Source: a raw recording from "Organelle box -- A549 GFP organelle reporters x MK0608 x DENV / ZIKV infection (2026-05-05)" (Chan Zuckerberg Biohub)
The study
Live human lung adenocarcinoma cells (A549), each well with one GFP organelle marker and one mCherry virus reporter, are imaged with or without dengue or Zika virus, and with MK-0608 (an inhibitor of viral genome replication) or its solvent DMSO.

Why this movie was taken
It is one field of 16 in well E2, uninfected with DMSO, the vehicle control for the Zika-infected and MK-0608 wells. Top left: GFP-SEC61B (endoplasmic reticulum), a maximum projection that may not span the cells' whole depth. Top right: label-free phase, one plane. Bottom left: mCherry pAL17, a ZIKV translocation sensor; from general knowledge, not the record, such sensors are anchored in the endoplasmic reticulum and move into the nucleus once cut by the viral protease. Bottom right: merge, GFP green, mCherry magenta. Spinning-disk confocal, 0.353 µm per pixel in the full-size file. Only 4 frames, at 0, 6, 12 and 18 h after the first, so cells can move, divide or detach unseen. Fluorescence is shown with gamma 0.7 and fixed contrast; bright parts can saturate. Bleaching, drift and focus are uncorrected. Fields of one well may overlap.

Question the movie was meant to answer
Without virus or drug, what do the cells, the endoplasmic reticulum marker and the sensor look like, and do they change over 18 h?

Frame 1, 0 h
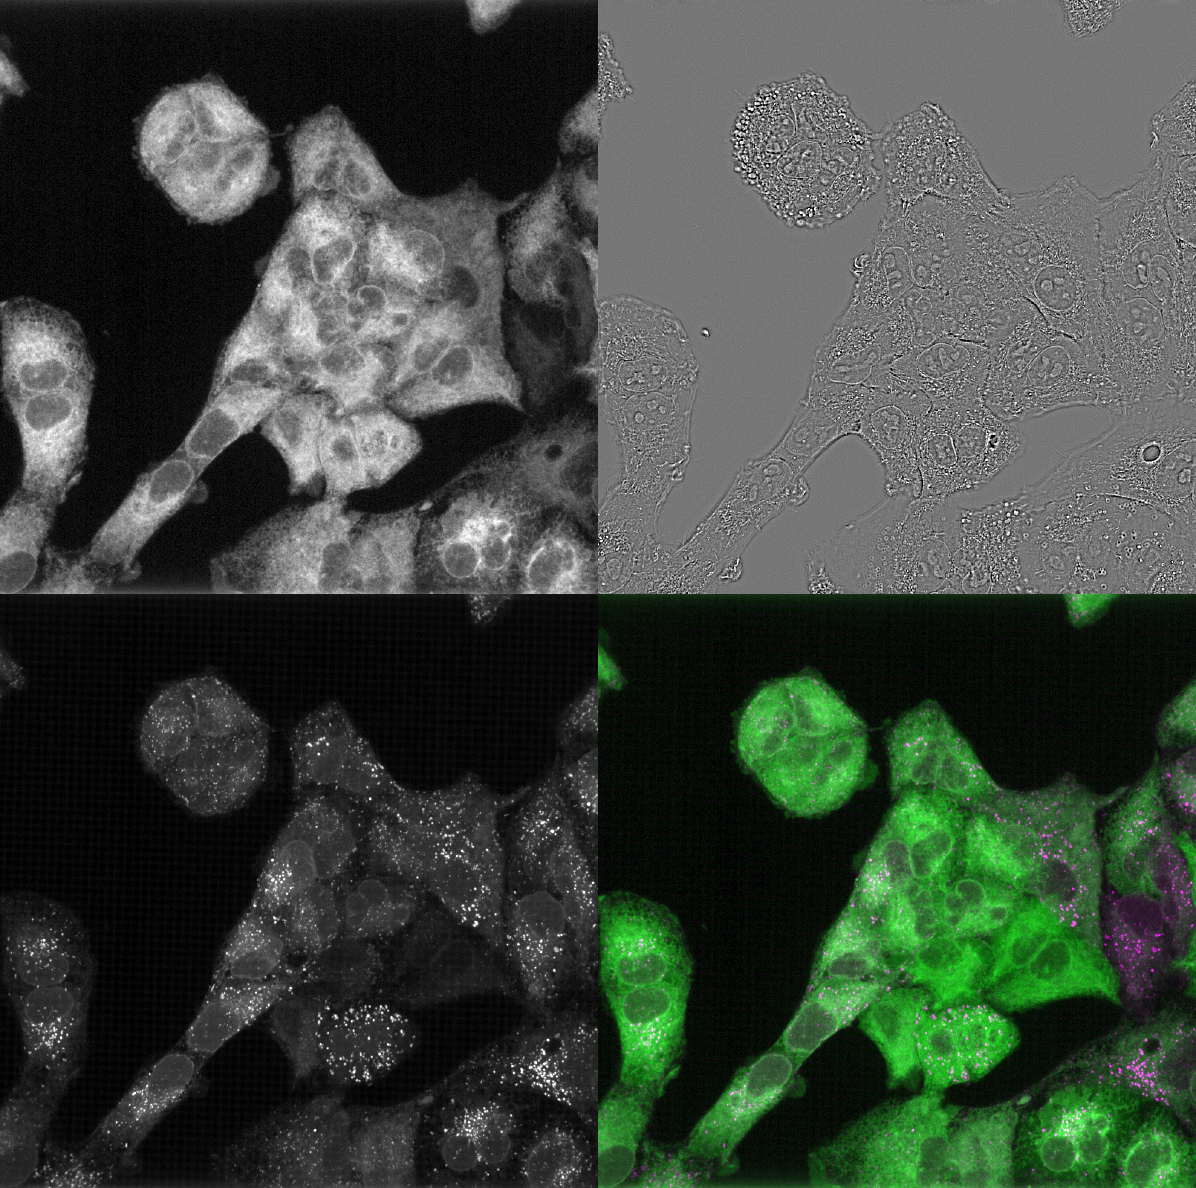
These A549 cells form an adherent epithelial colony, at this point without virus or drug, and provide the baseline against which infected wells can be read. SEC61B is a subunit of the translocon, through which new secretory and membrane proteins enter the endoplasmic reticulum (ER). Flaviviruses make their polyprotein and build replication sites on this membrane, so infection would be expected to reorganise it. The sensor should stay on the ER unless viral protease cuts it and frees mCherry to enter nuclei, as a similar ER-anchored reporter does in dengue infection (PMC9640912).

The ER now fills the cytoplasm and continues into the nuclear envelope, with SEC61B outlining darker nuclei and resolving into a fine network at thin cell margins. Cells cover about half the field and spread in contact with one another. One compact, rounded cluster holds several nuclei divided by internal borders; it stands apart but is already bridged to its nearest neighbour by a thin ER-containing strand. Some cells carry lobed or multiple nuclei, and one near the colony's lower margin has a vacuole that excludes the ER, so irregular forms exist without infection.

The sensor shows faint nuclear rims and a dim nuclear signal, roughly level with the diffuse cytoplasmic signal and so not an accumulation. Its brightest signal is cytoplasmic puncta, probably lysosomes or aggregates, since mCherry resists acid quenching (PMC3931630). Cells differ widely in both markers; one at the colony's flank has little SEC61B but clear sensor, so each cell is best compared with itself.

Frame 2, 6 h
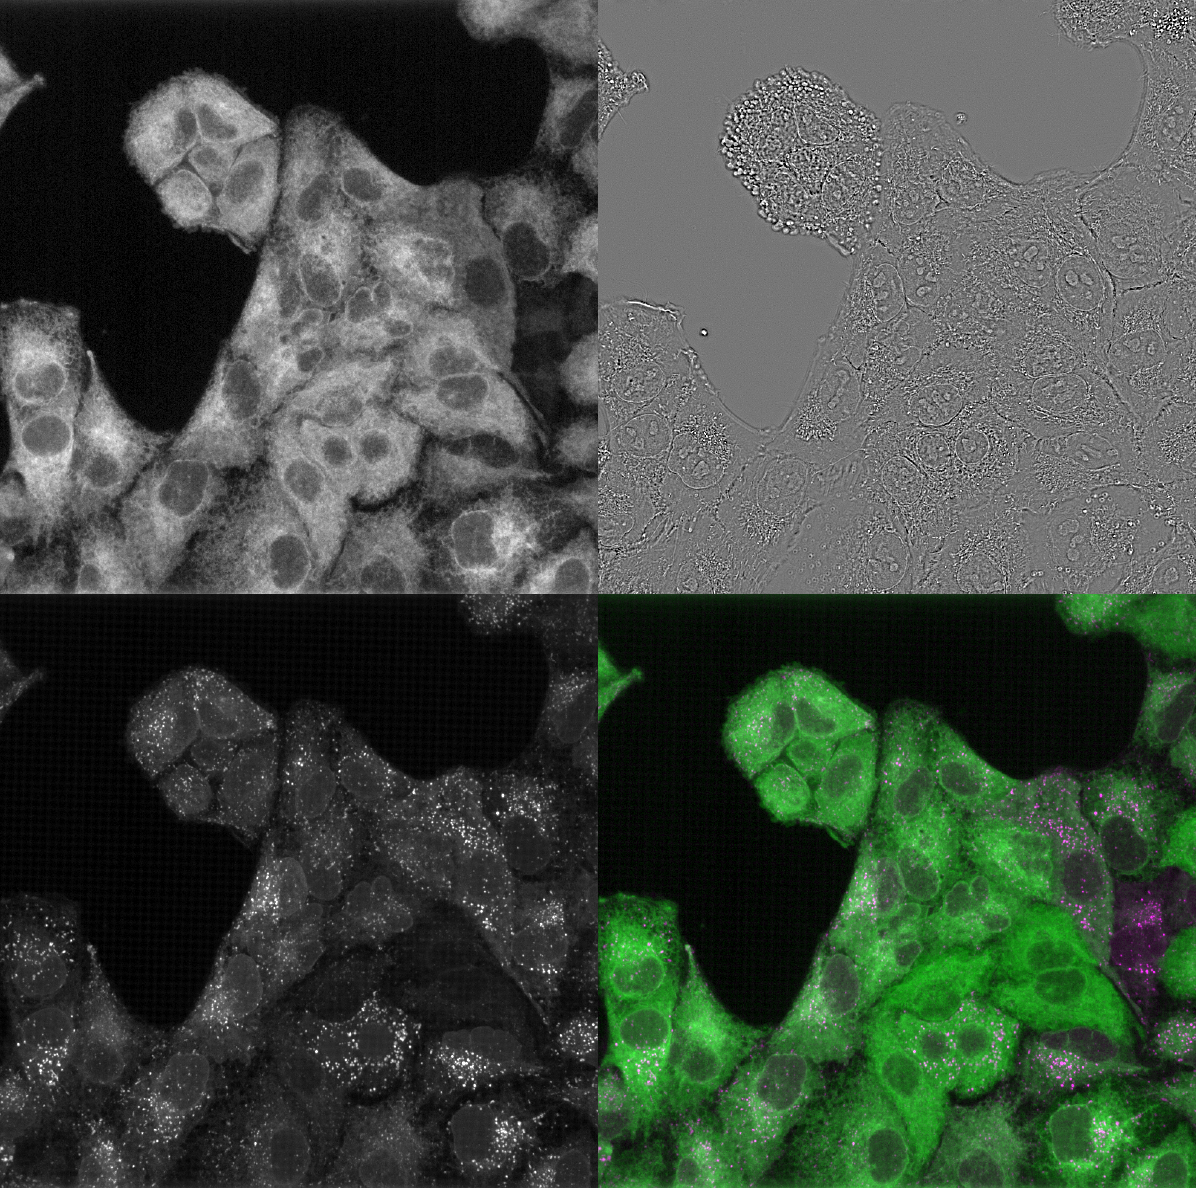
The colony is closing its gaps, mainly by cell spreading and movement, as expected of healthy epithelial cells with free surface. The narrow strand at the lower left has broadened into a continuous sheet, and cells now fill the space below the central group. The compact cluster has come into contact with the colony yet stays rounded, its separate cells more clearly outlined by ER-free borders. Smooth, concave free edges suggest contractile actin cables under tension, though actin is unlabelled. Division could add cells between frames, but no mitosis is caught here.

As cells flatten, SEC61B resolves more of the peripheral ER network and leaves nuclei more sharply outlined. Its somewhat lower brightness in the central cells probably reflects thinner cytoplasm, with bleaching or focus also possible.

The sensor remains in cytoplasmic puncta, often gathered beside nuclei, without clear nuclear accumulation, so there is no sign of its cleavage. The SEC61B-poor, sensor-positive territory at the right persists, consistent with stable differences in expression between cells.

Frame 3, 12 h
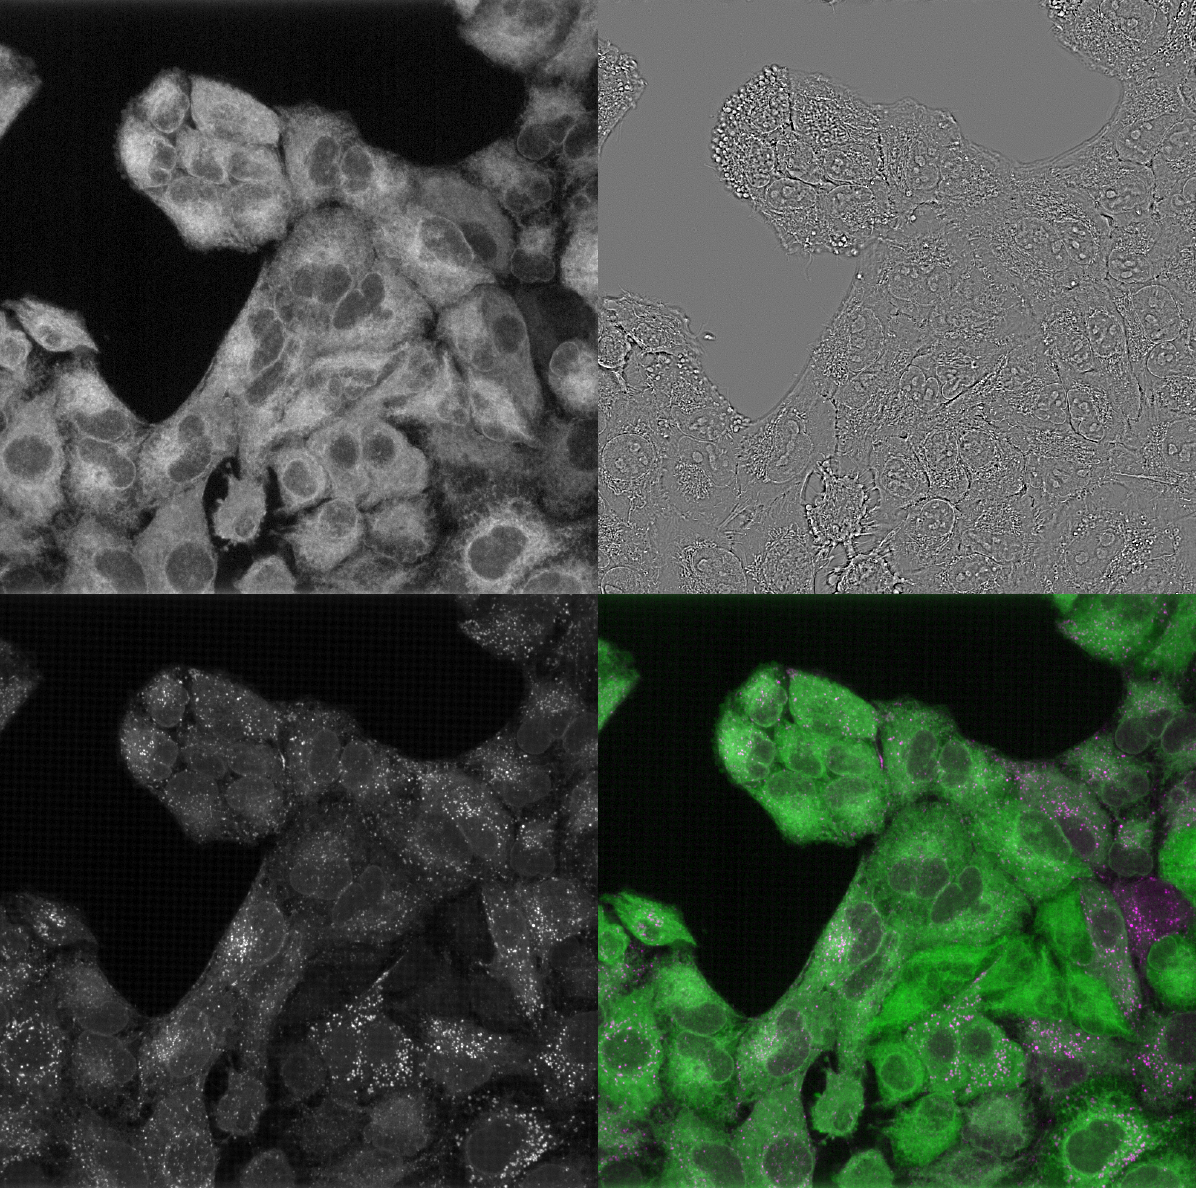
The colony is rearranging rather than simply filling in. The compact cluster has joined it along a broad contact and is flattening there: the coarse, refractile texture that covered it in phase is now mostly confined to its far side. More nuclei are distinguishable within it, perhaps because of spreading, division or both. Central cells have changed neighbours, some squeezed into narrow wedges, and large, lobed nuclei persist among them.

The sheet has opened below the central group, where a broad, flat territory lay six hours earlier. Two contracted cells now sit in that gap side by side, joined by a short bridge and tethered to their surroundings by fine strands resembling retraction fibres. The pairing suggests daughters re-spreading after an unseen division, since cells rounding for mitosis keep retraction fibres (PMC9106588); detachment or injury remains possible. On the left patch, two more small cells with sharp phase borders lie beside each other where a broad cell with a large, lobed nucleus was, perhaps a second such pair, and one holds concentrated SEC61B.

The ER still forms nuclear rims and peripheral network. The sensor stays mostly in puncta, some lined along a thin process from the sensor-rich, paired-nucleus cell (or two closely joined cells), with no clear nuclear accumulation, so these shape changes occur without evident sensor activation.

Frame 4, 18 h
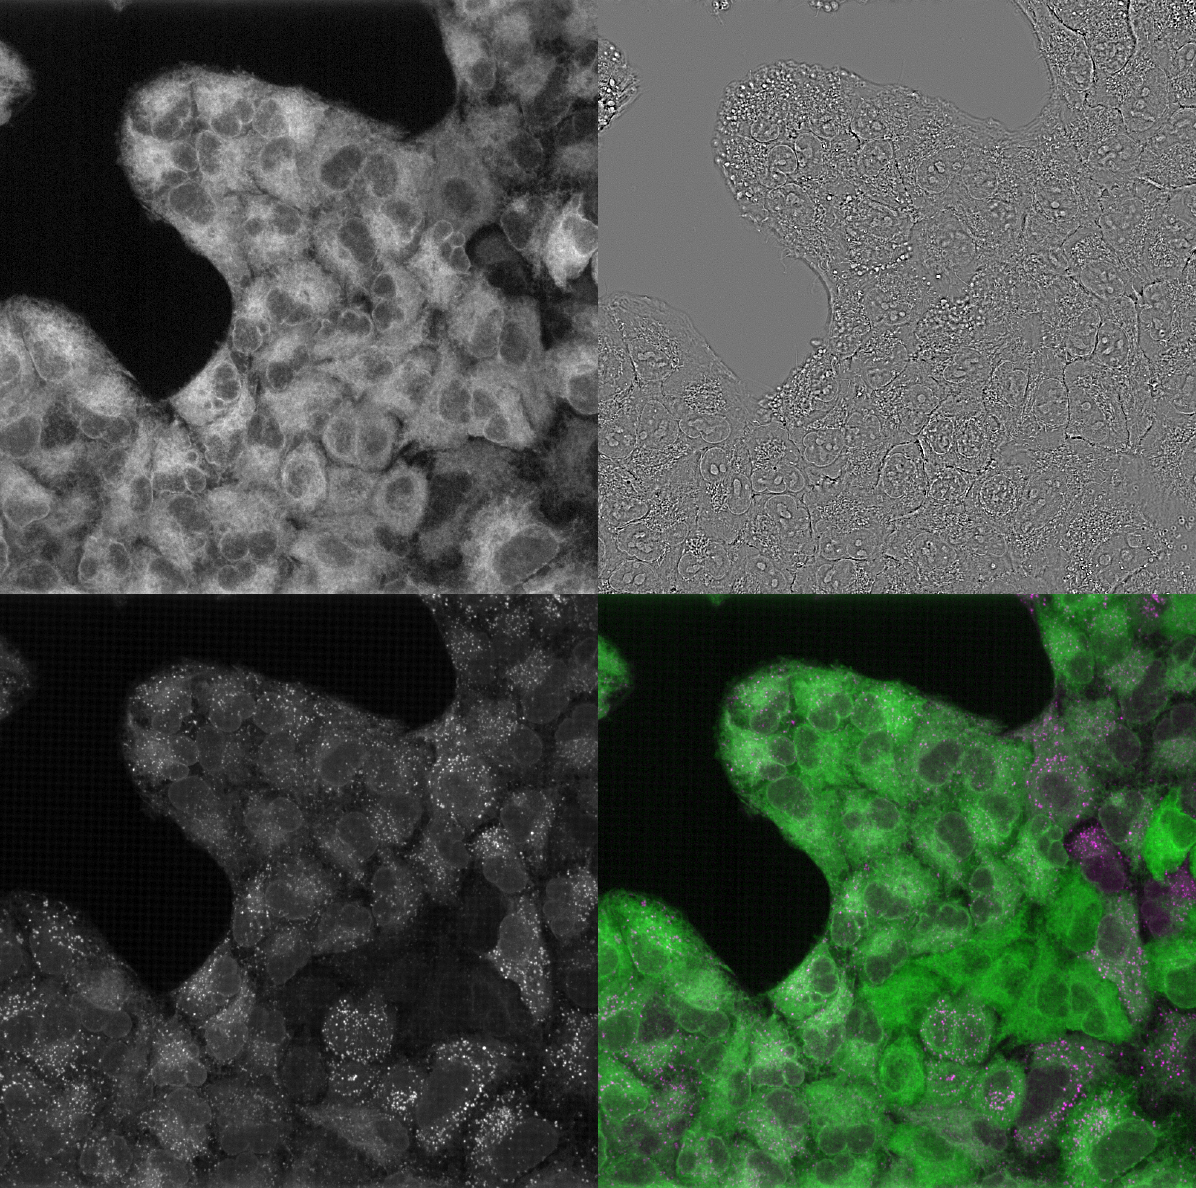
The colony is becoming denser and more continuous, now covering nearly three quarters of the field. The compact cluster has spread into its neighbours, losing its outline though not all of its granular texture, and cells now fill the notch beneath it, so the long, taut free edge there has become a short, rounded bay. The gap around the two contracted cells has closed, so the loss of cohesion was transient, as expected if they were re-spreading; their identity cannot be traced. At the colony's flank another cell is now contracted, ragged and bright in SEC61B.

Where the large cell with lobed nuclei lay, there are now several smaller cells with smaller nuclei, and two compact cells hold sensor but little SEC61B where one broad territory was. Unseen divisions probably contributed, along with inward movement. Several cells carry clustered small or lobed nuclei, perhaps from faulty mitosis, again without virus.

The ER keeps its nuclear rims and reticular cytoplasm, with no large infection-like aggregates. The bright puncta of the sensor-rich pair are now shared between a rounded pair of nuclei, over which puncta lie in projection, and two compact neighbours. Together they hold nearly the punctate signal present six hours earlier and the rounded pair less than half, so division has probably partitioned it. Nuclei elsewhere stay about level with diffuse cytoplasm, so growth and rearrangement proceed without evident sensor cleavage.

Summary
These A549 cells maintain an ER continuous from the nuclear envelope to the cell margin while they migrate, form contacts and probably multiply. At 0 h the colony had open gaps and a compact cluster linked to it only by a thin strand. By 6 h cells had spread across the lower gaps and the cluster had touched its neighbours, still rounded. By 12 h it had joined along a broad contact and begun to flatten, while cells in the sheet changed neighbours and a small gap opened around two contracted, bridged cells, possibly new daughters. By 18 h that gap had closed, the cluster had merged into a dense sheet, and only a short, rounded bay remained of the long concave edge. Cell cover rose from about 49% to 73% of the field, and nuclei roughly doubled by eye. This suggests division, although entry from outside the field contributes and no mitosis was caught here; another field of this well does show a metaphase-like cell. Throughout, SEC61B marked nuclear rims and reticular cytoplasm, while the sensor stayed mainly in cytoplasmic puncta. With no virus there should be no viral protease to cut it, and nuclei never filled with mCherry.

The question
The movie answers this well for location and partly for brightness. All four frames show SEC61B on nuclear envelopes and a cytoplasmic network, and the sensor in puncta with faint nuclear rims and dim nuclei. In ten nuclei sampled per frame, nuclear sensor stayed about level with surrounding cytoplasm (ratio 0.9–1.1). In one Zika-infected field, mCherry-filled nuclei chosen at 18 h gave about 6, and SEC61B gathered into bright masses beside nuclei; neither change appears here, although slight leakage could be missed. Brightness does drift: SEC61B per cell area fell by about a tenth by 6 h, more in its brightest parts, then changed little, and the punctate sensor signal per cell area fell by about a third over 18 h. Because summed SEC61B and diffuse sensor rose across the field while summed puncta changed little, spreading and growth may dilute the puncta; bleaching, focus and cell entry are not excluded. Similar puncta dimming occurs in the other uninfected fields checked. Infected wells should be compared at matched time and density. Without untreated wells, DMSO effects cannot be excluded.

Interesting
First, the sensor is mostly punctate, although an ER-anchored protein should follow SEC61B. Puncta may be lysosomes holding acid-resistant mCherry, or aggregates, and at 18 h one sensor-rich pair's puncta appear shared among several compact cells. I am confident of the puncta, moderately of the sharing, unsure of their identity. LysoTracker, LAMP1 staining, blocking autophagy and frequent imaging through division would test this.

Second, many cells have lobed, clustered or multiple nuclei, apparently more often at 18 h. Faulty mitosis, inherited instability or light damage could explain this, but overlapping cells in projection could mimic it. I am moderately confident of the shapes, not of an increase. A DNA and membrane stain, imaging every 5–10 minutes and unilluminated controls would help.

Third, the compact cluster lost much of its granular, refractile surface in phase as it merged, first mostly on the side touching the colony (12 h), with some still on the far side at 18 h. Contact might promote flattening, or the cluster may simply have been spreading late. I am confident of the flattening, unsure of the cause. Follow isolated and touching clusters, with actin and E-cadherin labelled and E-cadherin blocked.

